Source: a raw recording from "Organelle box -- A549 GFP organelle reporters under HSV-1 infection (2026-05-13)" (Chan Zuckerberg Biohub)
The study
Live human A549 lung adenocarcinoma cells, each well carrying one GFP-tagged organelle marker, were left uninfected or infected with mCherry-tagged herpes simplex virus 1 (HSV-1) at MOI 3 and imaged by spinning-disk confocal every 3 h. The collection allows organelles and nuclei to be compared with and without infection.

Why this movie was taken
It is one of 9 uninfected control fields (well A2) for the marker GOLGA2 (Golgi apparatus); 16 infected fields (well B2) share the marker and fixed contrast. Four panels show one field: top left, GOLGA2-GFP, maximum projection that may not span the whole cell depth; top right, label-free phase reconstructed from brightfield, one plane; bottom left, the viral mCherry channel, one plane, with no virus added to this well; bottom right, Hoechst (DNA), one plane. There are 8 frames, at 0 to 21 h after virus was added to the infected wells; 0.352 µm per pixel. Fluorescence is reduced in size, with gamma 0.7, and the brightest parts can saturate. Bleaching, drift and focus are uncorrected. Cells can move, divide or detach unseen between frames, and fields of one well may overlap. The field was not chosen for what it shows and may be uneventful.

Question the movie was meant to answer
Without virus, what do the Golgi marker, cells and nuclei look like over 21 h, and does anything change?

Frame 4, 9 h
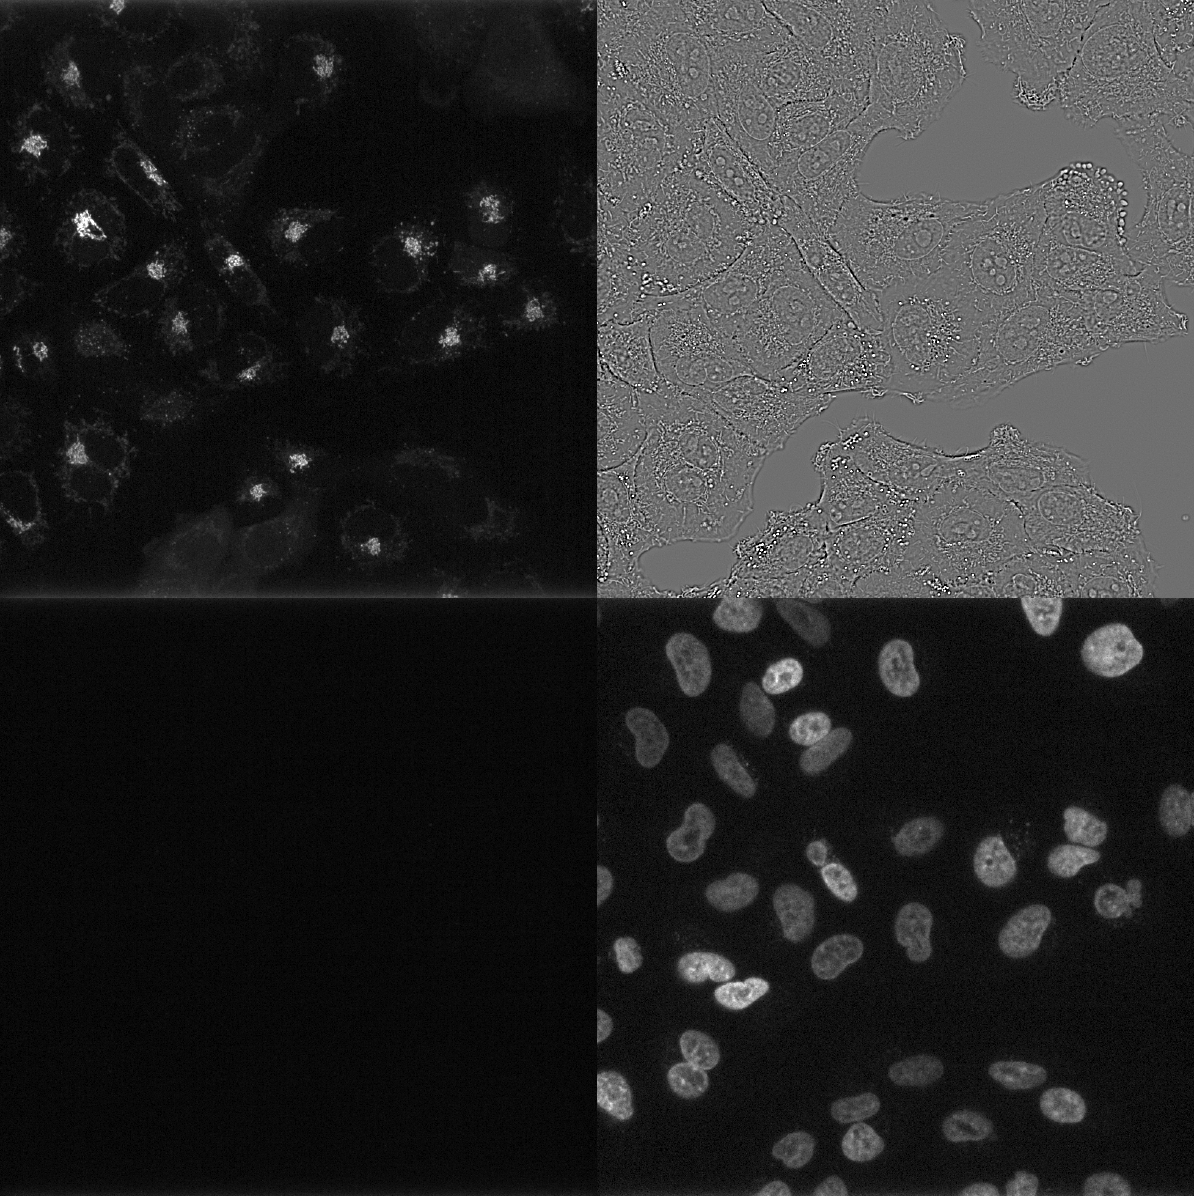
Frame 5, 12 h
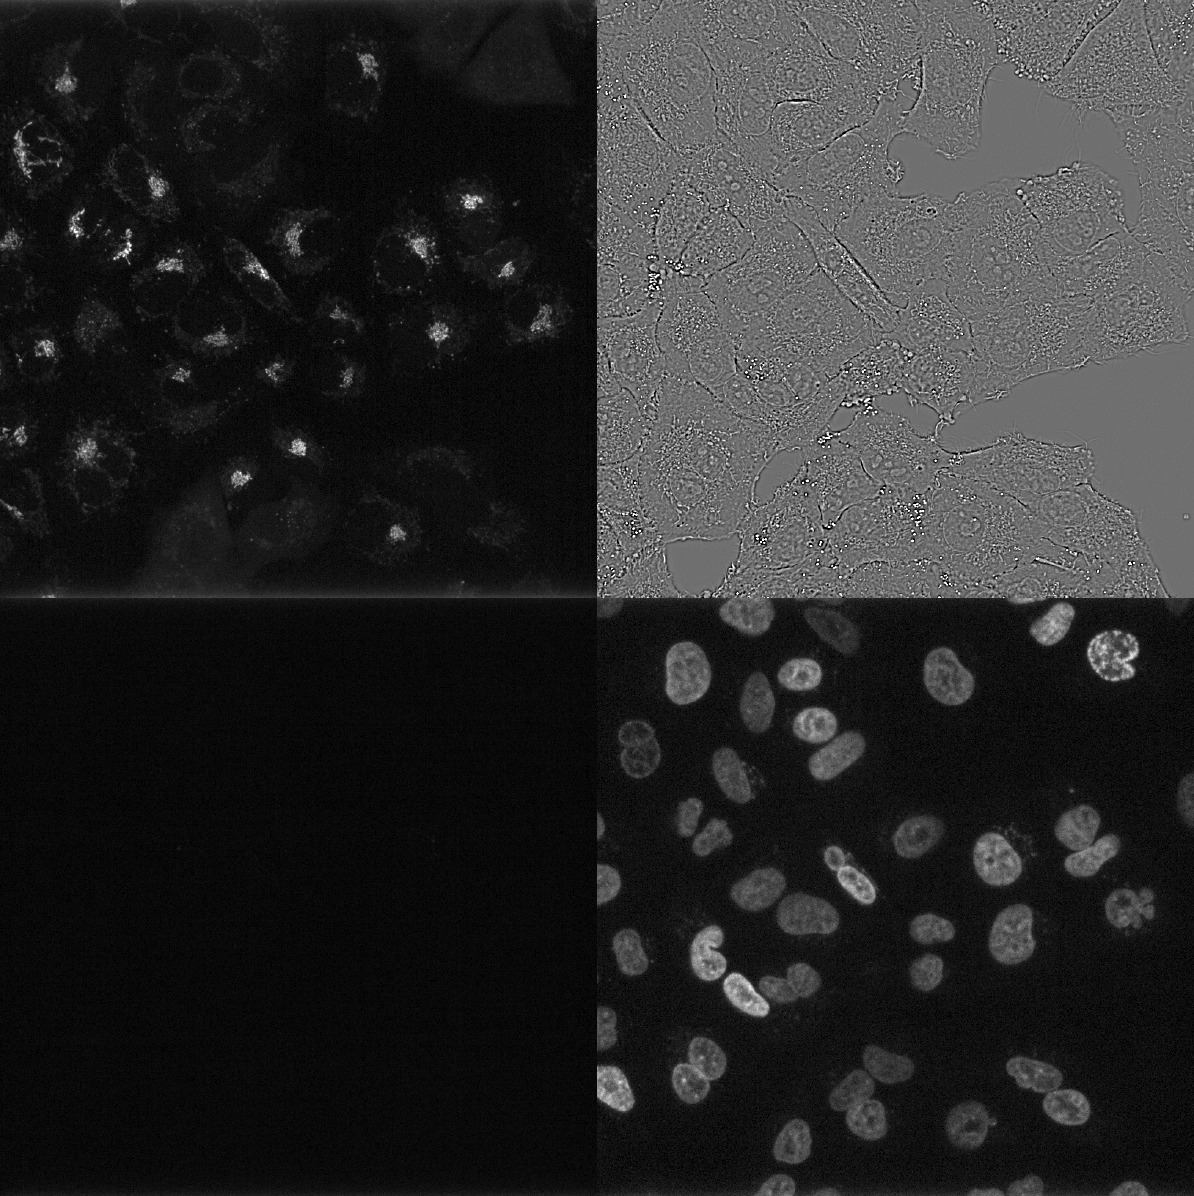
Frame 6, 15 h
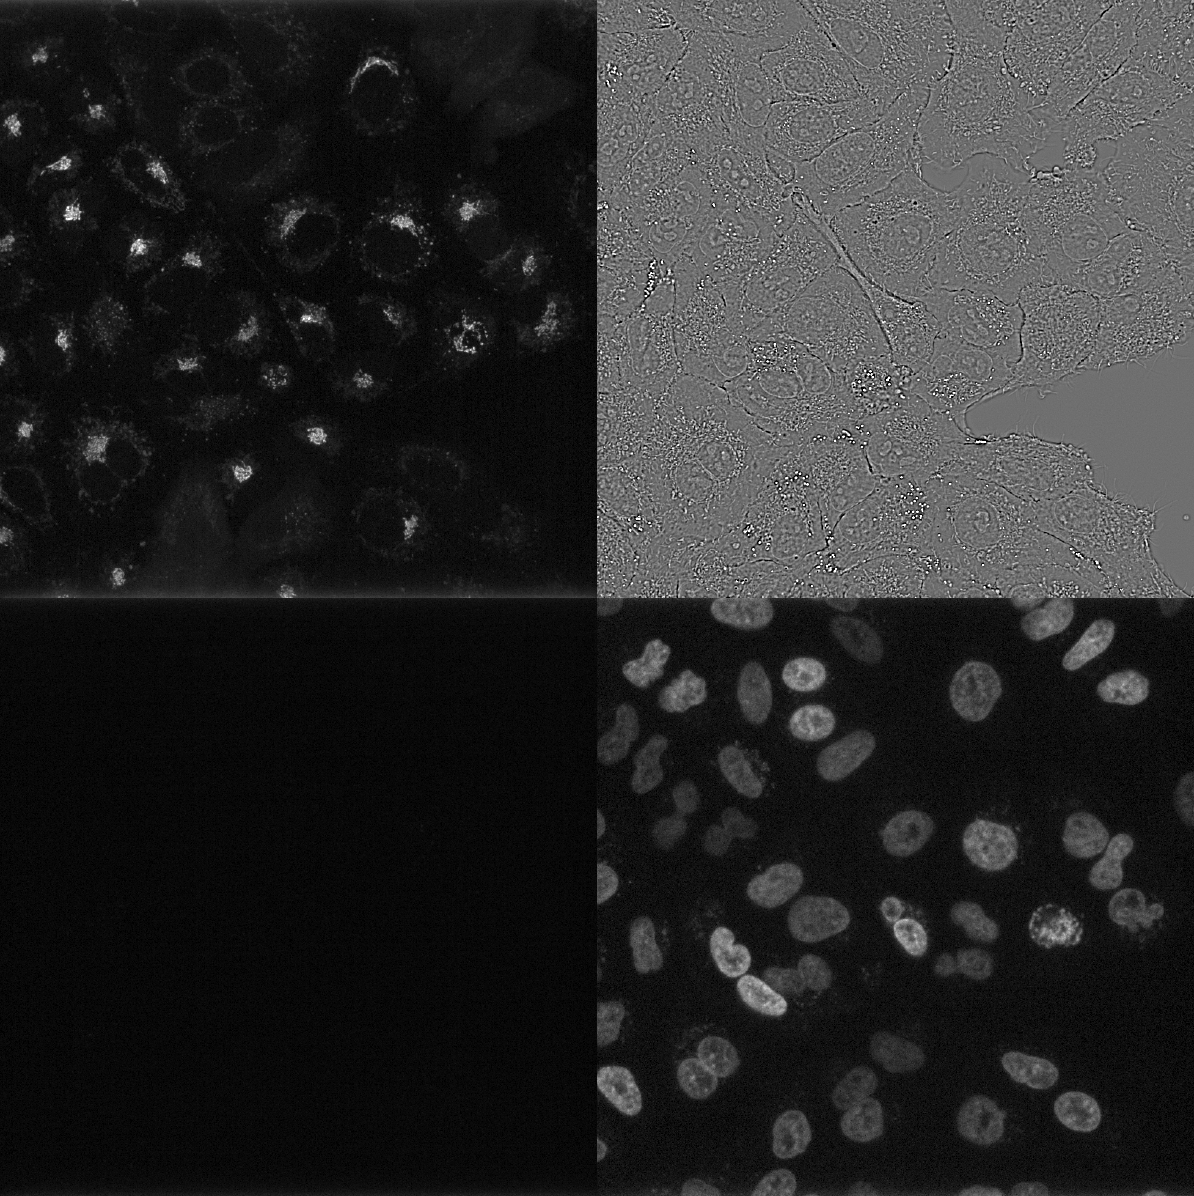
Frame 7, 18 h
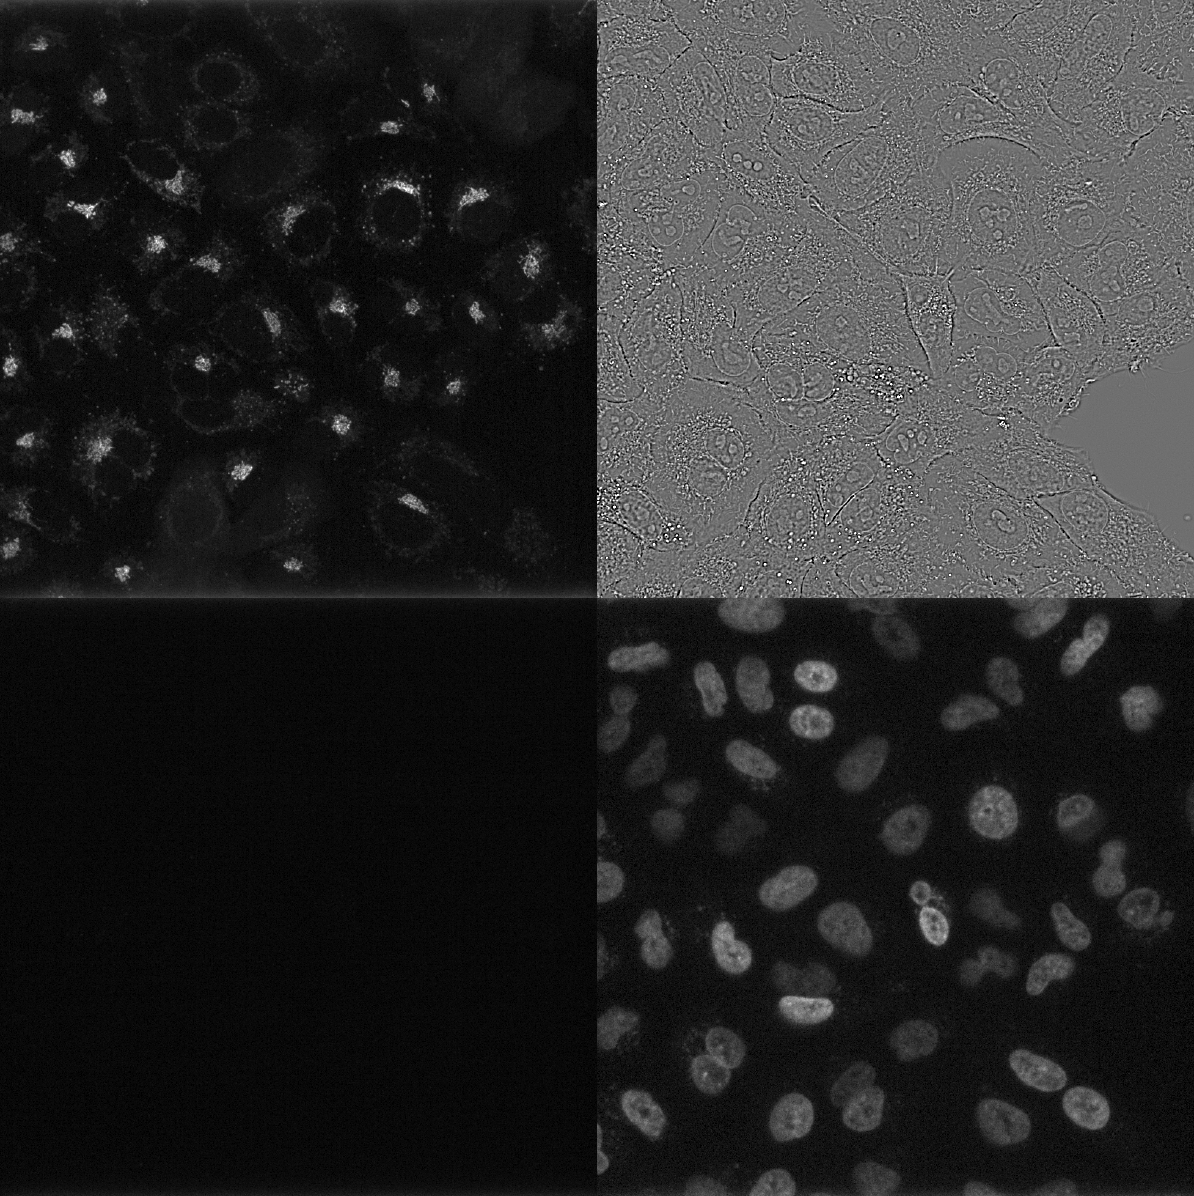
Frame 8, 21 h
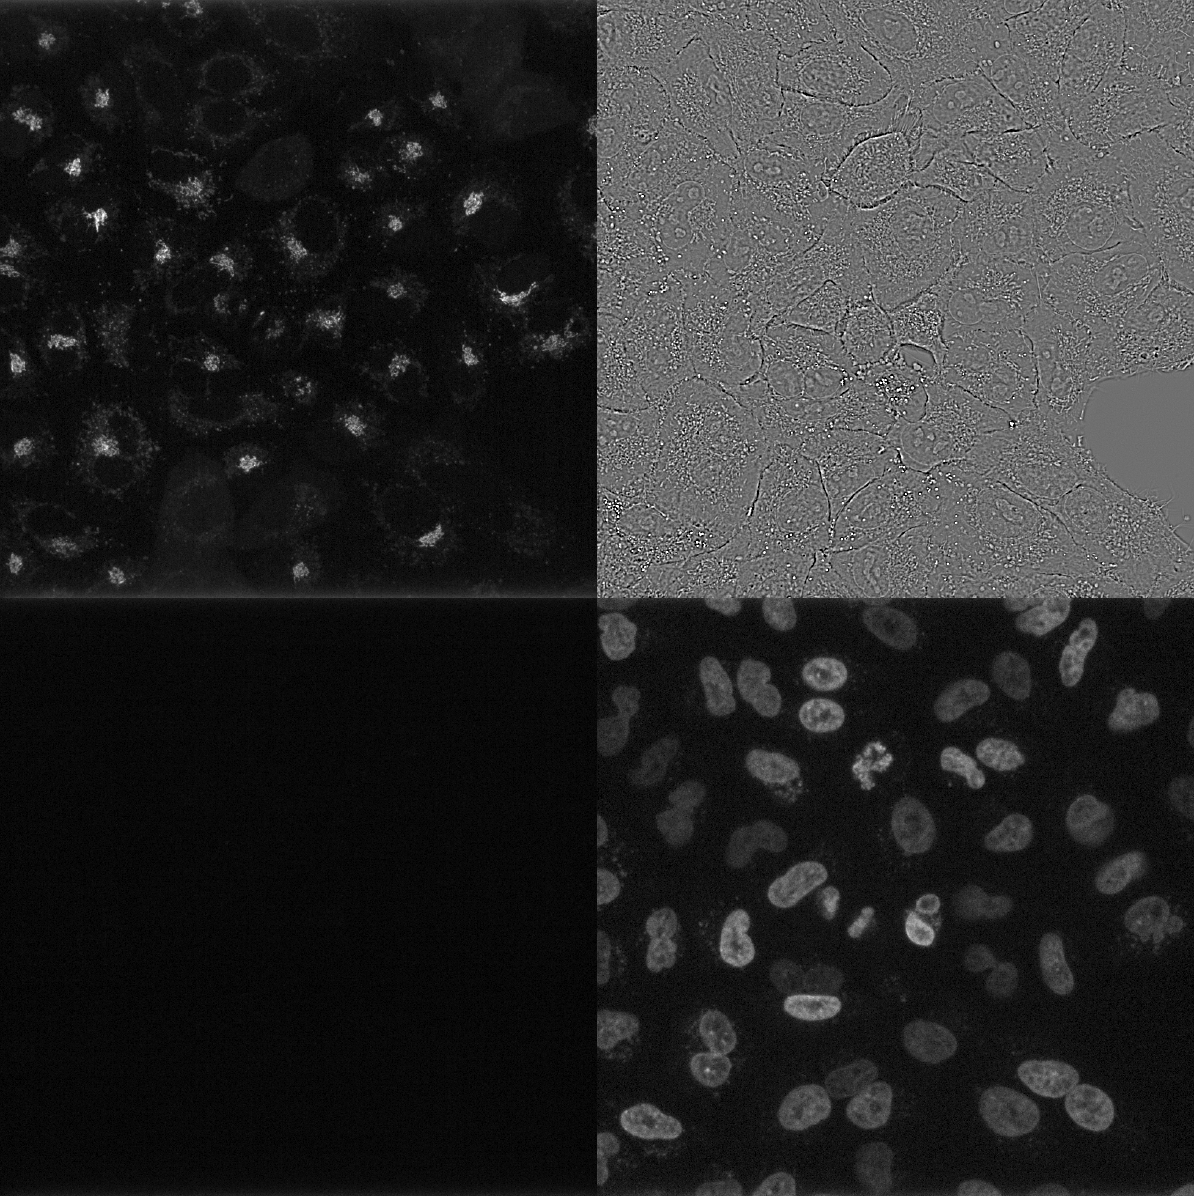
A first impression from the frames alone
Apparent anucleate cytoplast keeps a Golgi share for at least 9 h but does not gather it. After an unseen mitosis between 9 and 12 h, two small nuclei lie pressed together with one GOLGA2 cluster. A neighbouring body carries GOLGA2 signal but has no nucleus visible in Hoechst or phase. Its GOLGA2 loosens into spots by 15 h and stays scattered to 21 h, while true daughters elsewhere regather their Golgi within about 3 h. If real, this is a natural comparison within one division: Golgi inherited with and without a nucleus. Failure to gather could mean a missing or inactive centrosome, loss of newly made protein, or declining health. The furrow cutting beside both chromatin masses rather than between them is also unusual.

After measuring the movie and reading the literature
Golgi breaks up in apparently nucleus-free cell piece
In one uninfected lung cancer cell that apparently divided unseen, leaving both nuclei on one side, the piece with no visible nucleus held a Golgi cluster about as bright and compact as its two-nucleus partner's, but three hours later its Golgi was in several spots while the partner's stayed in one main cluster.

This rests on one event. The division was not filmed, and neither full separation nor absence of DNA through the whole depth can be tested: Hoechst and phase are single planes and there is no membrane or centrosome marker.

In this uninfected A549 field, a cell with one nucleus at 9 h is replaced at 12 h by two small nuclei pressed together, with a granular body to their right. Summed Hoechst of the pair (260k) is close to the earlier nucleus (235k), as for a neighbour that divided in the same interval.

Two Golgi clusters are present at 12 h with near-equal GOLGA2 signal, 58k by the nuclei and 56k in the body. They sum to more than the mother's 80k, so the body's share of the mother's Golgi is not established. The neighbour's daughters have their own Golgi. The body shows no nucleus in Hoechst or phase and no nuclear void in the GFP projection. Its Golgi stays 11-13 µm from any nucleus in 4 of 4 frames; no other persistent case appears in four uninfected fields, where the one other hit is debris, or in two infected fields.

The first reader's wording needs correction: at 12 h the body's Golgi is one compact cluster. It is in 6, 7 and 4 pieces at 15, 18 and 21 h, the sister's in one throughout. Only 2-3% of 350 comparable, non-independent measurements reach that at 15-18 h, but 11% do at 21 h. Several measures are weaker: at a lower threshold the sister has more pieces at 15 and 21 h, though one holds 97-99% of its signal; overall spread is ordinary and hull fill is as low in the sister. Bright signal also falls by 21 h. The break-up is therefore best supported at 15-18 h, mainly against the sister.

The best explanation is an off-centre cleavage, or shedding of a lobe after failed cleavage, leaving a binucleate cell and an anucleate piece. The main rival is a daughter whose Golgi lies in a lobe far from its nucleus; a thin neck cannot be excluded. Maximum projection makes signal shares approximate and could hide links outside the stack, but the sister in the same frames argues against it making the whole difference. Missing centrosome, lost microtubules and declining health are all untested causes.

The record has no paper. The nearest opened paper, PMC10858565, reports shed cytoplasm and odd divisions in drugged A549. What may be new is following the Golgi in such a piece beside its partner, once. Ten searches found no such report, a limited search. Imaging every few minutes with membrane, centrosome and full-depth DNA markers would decide.

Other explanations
1. Two ordinary daughters with pressed nuclei, the right one having its Golgi in a lobe joined by a neck (about 0.2). For: a line runs between the nuclei; at 12 h the body tapers towards the right nucleus. Against: 11-13 µm gap for 9 h has no other persistent case in 4 uninfected fields; the remaining Golgi lies over both nuclei; no GFP haze joins nucleus and body.
2. Cytokinesis failed and the binucleate cell later shed a lobe (about 0.2, overlaps the best explanation). 3 h sampling cannot separate it. Under it the compact cluster at 12 h need not have been regathered by the body alone.
3. Pre-existing cell with its nucleus out of plane (about 0.1). Against: no such cell or spare Golgi nearby at 9 h; no nuclear void; the dim pair, probably partly out of plane, still shows at 18-21 h.
4. Dying fragment (0.1 alone; as cause of the break-up, open). For: bright-pixel Golgi signal falls by 21 h. Against: lamella-like edges at 12 and 21 h; total GFP nearly constant 12-18 h.
5. Artefact (under 0.05 for the body; about 0.15 for the size of the break-up). Projection can overlay structures at different depths, miss Golgi outside the stack and undercount stacked signal, so integrated shares are approximate. It merges pieces separated in depth, so extra pieces are not made by overlap alone, but links outside the stack or dimmer than threshold could be missed. Reduced size and gamma 0.7 were handled by inverting gamma; no saturated pixels in the body or sister regions. Sister compact in the same frames argues against focus or bleaching. Hoechst and phase are one plane, the main limit on "anucleate".

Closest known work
Nearest opened: PMC10858565: live imaging of tumour cells including A549. Reports shedding of cytoplasm, a shed portion that apparently recovered, and cisplatin-treated A549 divisions where part of the cell took no part in mitosis and then joined a daughter. Same: cell line, pieces outside normal division. Differs: the A549 cases read are drug-treated, and Golgi is not followed in the passages read. Left as new: following GOLGA2 in an anucleate piece beside its binucleate partner, undrugged, in one event.
PMC10941482 (opened): forcing mitosis with an unsplit Golgi gives binucleate cells. Differs: drug-forced, fixed; no anucleate partner in passages found.
PMC554097 (opened): failed cytokinesis, and cytoplasts made by centrifugation. Differs: no Golgi in passages read.
PMC5177604 (opened): ECT2 and furrow position in human cells; polar illumination gave no polar furrows (8/8 cells). Differs: no anucleate daughter.
PMC7500557 and PMC12341899 (opened): enucleated cells; no match for Golgi in the first, background mention in the second (amoebae).
PMC8834581 (opened): Golgi-centrosome review; no match for cytoplasts. PMC544570 (opened): no match. PMC6713163 (abstract only).
From memory, unchecked: monopolar cytokinesis and unstable furrows can make anucleate pieces; laser-cut cytoplasts have been used to study Golgi formation. Searches did not return these papers.

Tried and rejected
Low Hoechst threshold rejected because cytoplasmic specks counted as nucleus; corrected in a check. Radius of gyration, hull fill and the component count above 60 do not clearly separate the body from other Golgi; they count against a strong dispersal claim and are reported. Attribution to the neighbour dividing at the same time rejected since both its daughters have a Golgi. A neck or bridge was looked for and not resolved. Hoechst decline of the pair at 18-21 h is probably focus and was not used. The claim of an inherited half share was withdrawn: the two parts sum to 143% of the mother.

